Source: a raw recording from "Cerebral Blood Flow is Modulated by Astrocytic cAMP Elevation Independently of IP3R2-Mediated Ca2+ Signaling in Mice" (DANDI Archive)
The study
The authors ask whether a rise in astrocyte cAMP changes the diameter of brain blood vessels in mice, and whether that needs calcium release through the IP3 receptor type 2. Other recordings use a light-driven cAMP-making enzyme (bPAC) in astrocytes; control mice, IP3R2 knockouts, startle and whisker stimulation serve as comparisons.

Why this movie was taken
It is one of several whisker-stimulation comparison recordings, not chosen for what it shows, so it may be uneventful. A control-group C57BL/6j female, 12 weeks old, under ketamine-xylazine, received 2 min of whisker stimulation; its start time is not stored. Somatosensory cortex is seen from above by one-photon macroscope. Albumin-mScarlet labels blood plasma, so surface vessels are bright. Left: fluorescence. Right: smoothed change from the first 20 s (grey none, white brighter, black dimmer; -5% to +5%). Bright lines along both walls of a vessel mean widening, dark lines narrowing; one bright and one dark wall means movement. Slow, even brightening of all vessels can come from background bleaching. Whole recording, 0 to 318 s, 160 frames, 2 s apart, each averaging 10 raw frames, so faster changes are blurred. Small sideways shifts were corrected and broad brightness changes divided out. Scale not recorded.

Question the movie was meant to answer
Do surface vessels change in diameter or brightness during the recording, and if so which, when and in what direction?

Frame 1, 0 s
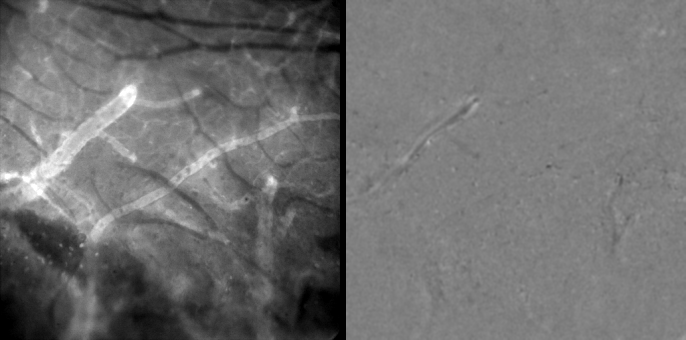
The cortical surface circulation is seen here near baseline. Pial arterioles feed penetrating branches, capillaries exchange oxygen and nutrients, and venules drain back to surface veins. Circulating albumin-mScarlet marks the plasma, so several trunks and their branches shine. Other vessels stay dark, probably because haemoglobin absorbs light there; brightness alone does not tell artery from vein.

Whisker deflection normally excites barrel cortex through the thalamus. Active neurons, interneurons, endothelium and probably astrocytes then relax arteriolar smooth muscle through nitric oxide, prostanoids and potassium, while veins respond more slowly and weakly. Astrocyte endfeet wrap these vessels, and the study asks whether their cAMP can set diameter without IP3R2 calcium release. This control recording offers a sensory comparison, under ketamine-xylazine, which alters tone and can weaken coupling.

Most vessels match the first-20-s average, as expected since this frame belongs to it. The wide, brightest trunk is the exception: faint paired light and dark stripes run along it, with the light side changing over near its blunt end. That is not the two-bright-wall pattern of dilation. It probably reflects slight movement, or shifting streams of plasma and red cells within the lumen. A weaker dark trace marks a vessel on the far side of the field.

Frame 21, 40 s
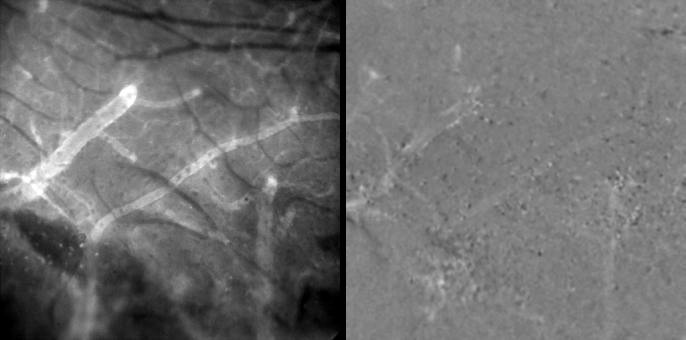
Pial vessels hold their calibre over these 40 s: no trunk or branch develops two bright or two dark walls, so arteriolar smooth muscle shows no resolvable relaxation or constriction. Stimulus onset is unknown, so this may simply be pre-stimulus tone.

The wide trunk's paired stripes change sides and shape within seconds, then give way by 34-40 s to a faint, more uniform brightening, while nearby vessels show no matching shift. That favours the stream explanation over movement: plasma-rich and cell-rich blood from different tributaries probably runs side by side, as known in veins, with their proportions fluctuating. The trunk is therefore perhaps a vein.

From about 26 s, faint brightening fills other labelled vessels too, including side branches, the long oblique vessel and the far-side vessel. Background bleaching could produce this, though a small rise in plasma content is possible. Growing light-dark speckle in the tissue more likely reflects slight drift or focus change than capillary responses.

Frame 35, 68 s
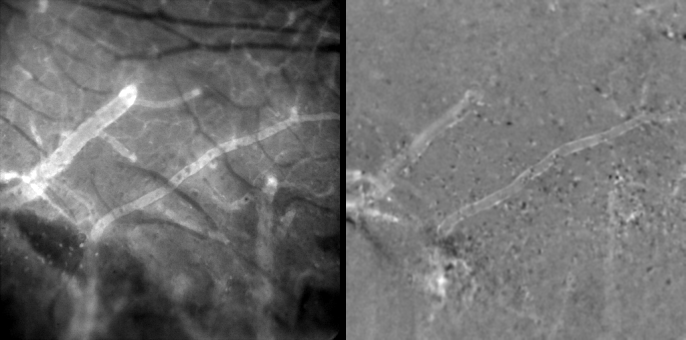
The long oblique vessel dilates abruptly. Within a single 2-s frame, at 66 s, both walls brighten along nearly its whole visible length, and its calibre, steady to within about 1% until then, is about 6% wider by 68 s. Strips at the wide trunk's base and the blurred vessel beyond the oblique vessel's lower end brighten in the same frame, so they probably belong to one pial arteriolar tree whose smooth muscle relaxes together. Whisker input has very probably begun: in other control recordings of this set, two clearly and a third faintly, vessels also widen at 66-70 s. In mouse barrel cortex, single-whisker stimulation widens pial arterioles by about 6% (PMC8270975). Blocking vascular gap junctions in rats roughly halves pial dilation (PMC6286957), so a conducted signal could recruit such a length at once. These frames cannot show whether astrocytes contribute.

The wide trunk gains no paired wall lines. Its brightening stays mostly inside the lumen and shifts in width and side, still fitting variable plasma streams in a probable vein.

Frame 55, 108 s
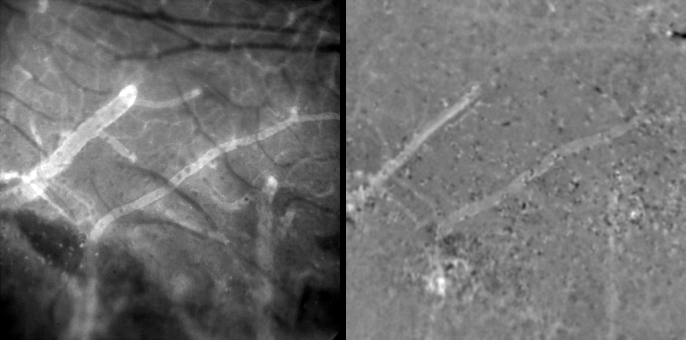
The long oblique arteriole stays dilated, but less strongly than at first. Its calibre is about 5% above baseline through 88 s and still about 3% above it at 100-108 s, so smooth muscle regains some tone without returning to rest. The paired bright walls look weaker from 74 s and give way to an evenly bright lumen by 102-108 s, partly because plasma signal rises inside the vessel too. An early peak that settles to a plateau is typical of sustained sensory stimulation under anaesthesia (PMC9780254), which fits continuing whisker input.

In the wide trunk, plasma brightening stays within the lumen and by 108 s narrows into a central streak, fitting changing plasma and red-cell streams rather than altered calibre. The branch near its base loses the brightness it had at 68-74 s.

The dark far-side vessels lose about 3-4% of their contrast by 100 s, faster than before the dilation. If they are veins, extra inflow may be diluting deoxyhaemoglobin in them, though bleaching or lower haematocrit remains possible.

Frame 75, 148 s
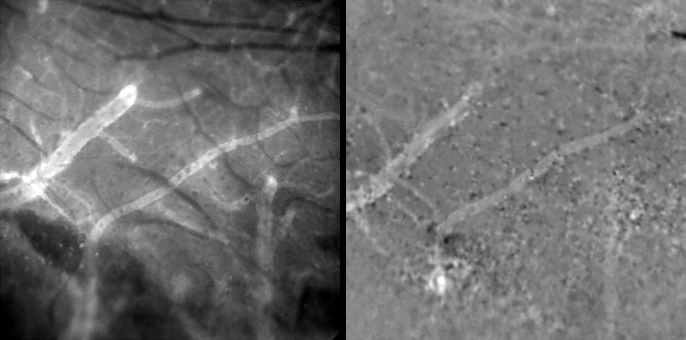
The long oblique arteriole settles into a shallow, sustained dilation. On average it stays about 2-3% wider than at the start through 148 s, with its lower part still 4-5% wider and its middle part nearly back to resting calibre. Even brightening across the lumen hides the wall lines, so this plateau is hard to see by eye; partly restored tone under continuing whisker input would explain it.

The wide trunk remains the most variable vessel. Its plasma-bright streak is narrow at 122 s, and lies toward one side with a bright blunt end at 128 s. At 134 s a separate bright line runs along part of the opposite edge, gone as a distinct line by 142 s, and by 148 s brightening fills much of the lumen. This reshuffling over seconds fits shifting plasma-rich and cell-rich inflows in a probable vein better than slow changes in wall tone.

The junction at its base brightens more evenly by 148 s, and two thin parallel lines beside it persist; these follow separate labelled branches, not the walls of one dilating vessel. Bleaching or slightly lower haematocrit could explain the slow rise in plasma signal.

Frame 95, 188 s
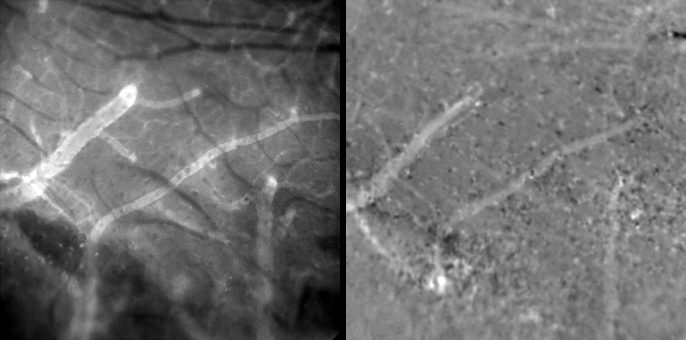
The long oblique arteriole ends its dilation abruptly. Its calibre, still 3-4% above the first 20 s at 170-184 s, falls to about 1% above it at 186 s and slightly below it at 188 s, as both walls dim together. The strips at the trunk's base, one thin branch and the blurred vessel beyond its lower end lose brightness over the same frames, so smooth muscle probably contracts along the whole tree. The fall comes 120 s after the dilation at 66 s, the length of the whisker stimulus, and four other control recordings show arterioles narrowing at 184-188 s. The stimulus very probably ended just before, withdrawing the dilating signals.

In the wide trunk, the plasma-bright stream narrows to a sharp central streak at 162-168 s, then broadens by 182-188 s without paired wall lines, as expected of changing inflows in a probable vein. Beside the junction, the near margin of the dark patch darkens while the opposite margin brightens, perhaps because tissue moves back as the base vessels narrow.

The vertical vessel brightens more clearly from about 168 s, but as a single band, suggesting more plasma signal rather than relaxing smooth muscle.

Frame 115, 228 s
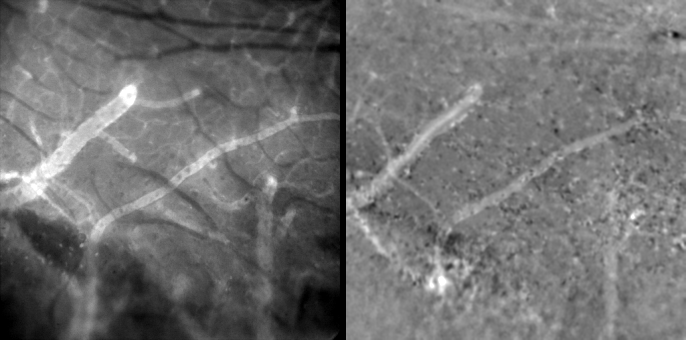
The long oblique arteriole briefly regains more tone than it had at rest. Its calibre dips to about 2% below the first-20-s average at 192-196 s, then returns to within about 1% of it from 208 s onward. A small undershoot could follow when the dilating signals stop before smooth muscle has readjusted, though a dip this size is only a few times the scatter before the dilation. The vessel's even lumen brightness also returns.

In the wide trunk, plasma and red cells continue to redistribute: the plasma-bright stream is broad at 188-194 s, tightens to a sharp streak at 222 s and spreads again by 228 s. A short bright line appears at 222-228 s near the blunt end, along the edge facing the long oblique vessel. It recalls the edge line at 134 s and has no partner on the opposite wall, so a marginal plasma stream is likelier than dilation.

The thin branch between the two vessels grows clearer. The dark patch's bright and dark margins persist, suggesting a lasting small displacement.

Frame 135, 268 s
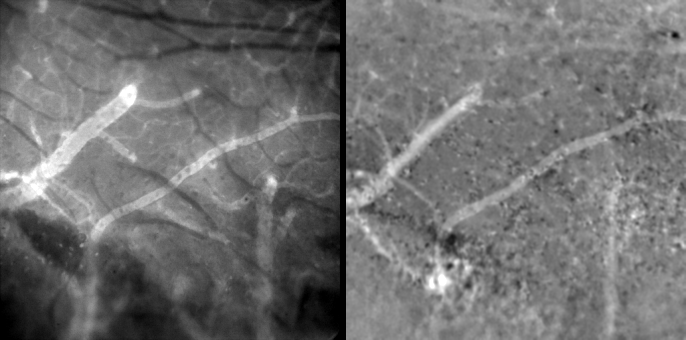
The long oblique arteriole now stays near its resting calibre, within 1-2% of the first-20-s average and without paired wall lines, so smooth muscle has settled after the dilation ended near 186 s. Plasma signal meanwhile rises slightly in several surface vessels together, which does not require a change in tone.

In the wide trunk, the one-sided edge line is still visible at 234 s but lost as a distinct line by 242 s. The lumen then stays broadly bright through 268 s, suggesting that its plasma and cell streams are distributed more evenly. The curved branch at its blunt end becomes faintly visible from 248 s, and the vertical vessel goes on brightening along its length.

This shared component could arise if tissue autofluorescence bleaches while flow replaces labelled plasma, raising relative vessel signal after brightness correction; slightly lower haematocrit remains possible. The dark patch's margins change little, consistent with a lasting displacement.

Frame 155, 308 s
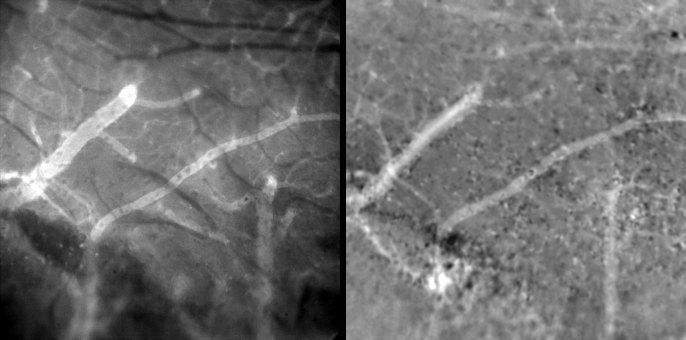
The surface vessels remain at stable calibre to near the end of the recording, with no sustained smooth-muscle relaxation or constriction. Plasma and red cells keep redistributing in the wide trunk: the plasma-bright stream fills much of the lumen at 282 s, sharpens into a streak by 288-294 s, then broadens by 308 s as the trunk's base brightens. With no paired wall lines, this still fits variable inflow streams in a probable vein.

The long oblique and vertical vessels keep their even brightness. The dark far-side vessel is also somewhat clearer as a bright band by 302-308 s, meaning it has become less dark relative to tissue. Because this vessel is darker than its surroundings, narrowing would brighten its walls, but the band lacks two distinct edge lines. Slightly lower haematocrit could brighten dark and labelled vessels alike, as could bleaching of tissue background while flow renews plasma label; these frames cannot separate them.

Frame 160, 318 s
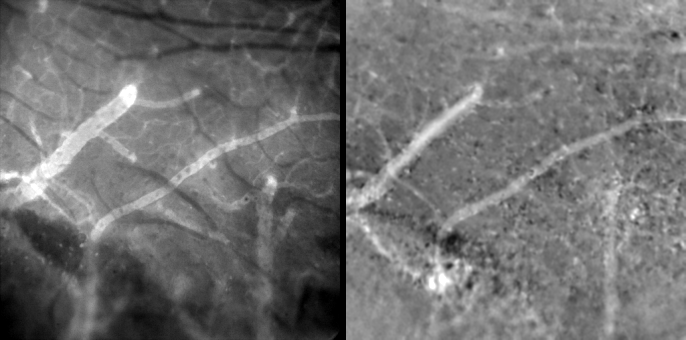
The surface vessels end the recording without resolvable smooth-muscle relaxation or constriction. Over these last 10 s the long oblique and vertical vessels keep their even, faint plasma brightening, and neither they nor the far-side vessel gains paired wall lines. In the wide trunk, the plasma-bright stream changes only subtly in width and sharpness, within its usual fluctuation, as expected if mixed inflows continue to drain through a probable vein.

Across the whole movie, the long oblique arteriole widened by about 6% at 66-68 s, held a 2-5% dilation for two minutes, narrowed within about 4 s from 186 s and has since stayed near its resting calibre. This is very probably the whisker response, since it lasted as long as the stimulus and other control recordings change at the same times. The slower brightening that spread through many vessels and continued after the dilation ended more likely reflects background bleaching or slightly lower haematocrit than altered tone. Neurovascular coupling therefore persists under this anaesthesia, but an astrocyte role in it cannot be judged from this recording.

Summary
Pial arterioles set inflow to the cortex through smooth-muscle tone, which active neurons and neighbouring cells can lower, while venules and surface veins drain the tissue. Albumin-mScarlet reports the plasma in these vessels. At 0-64 s calibre stayed near baseline. At 66 s the long oblique vessel widened along nearly its whole length within one frame, reaching about 6% by 68 s, and strips at the trunk's base and a continuing lower vessel brightened with it. It is therefore probably a pial arteriole whose smooth muscle relaxed together with its tree. The dilation eased to about 5% through 88 s and 2-4% until 184 s. It ended abruptly at 186-188 s, dipped to about 2% below baseline near 194 s, and returned close to rest by 208-214 s. The wide trunk, probably a vein, showed no matching widening; its plasma stream kept narrowing, broadening and changing sides until the end.

A slow, faint brightening also spread through labelled vessels and reached the dark far-side vessels. It continued to 318 s, so tissue bleaching while flow renews plasma label, or slightly lower haematocrit, explains it better than tone.

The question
Yes, for diameter: the long oblique vessel and probably its connected branches widen at 66 s, stay wider for 120 s and narrow at 186-188 s. No lasting change in calibre was resolved in the trunk or dark vessels. The start of stimulation is not stored, but 120 s equals the stimulus length. Of four other control recordings, two widen clearly and one faintly at 66-70 s, and all four narrow at 184-188 s. Stimulation therefore very probably ran from just before 66 s to just before 186 s, and this is a whisker-evoked dilation. For brightness, the trunk, oblique and vertical vessels and some thin branches rise slightly, and the dark vessels become less dark, which could be bleaching. The recording does not test an astrocyte role. In earlier work, functional hyperaemia was intact in mice lacking IP3R2 (PMC9780254).

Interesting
1. The dilation begins and ends within seconds along most of the arteriole, yet sags between. A conducted wall signal could switch it, since blocking vascular gap junctions in rats roughly halves pial dilation (PMC6286957), while adaptation of neurons or smooth muscle could lower the plateau. Confidence is high for the event and low for the cause. Timed stimuli with smooth-muscle and neuronal calcium imaging could separate these.

2. The wide trunk's plasma signal reorganises over seconds without paired wall lines or a change in calibre when the arteriole responds. Tributary streams may be mixing unevenly, as in veins; confidence is moderate, and its venous identity is unproven. Fast line scans with labelled red cells would show flow direction and layering.

3. The dark far-side vessels lose 3-4% of their contrast between about 66 and 100 s, then hardly change until after 200 s. If they are veins, extra inflow may dilute deoxyhaemoglobin, but the change does not reverse when the dilation ends, so confidence is low. Two-wavelength oxygenation imaging could test it.

4. The long oblique vessel carries a mottled pattern that hardly changes from 0 to 318 s. Fixed structures, such as mural or perivascular cells, may shade or border its lumen, since flowing cells should not hold position. Confidence is low as to which cells. Mural-cell and macrophage reporters, imaged in depth, could identify the source.

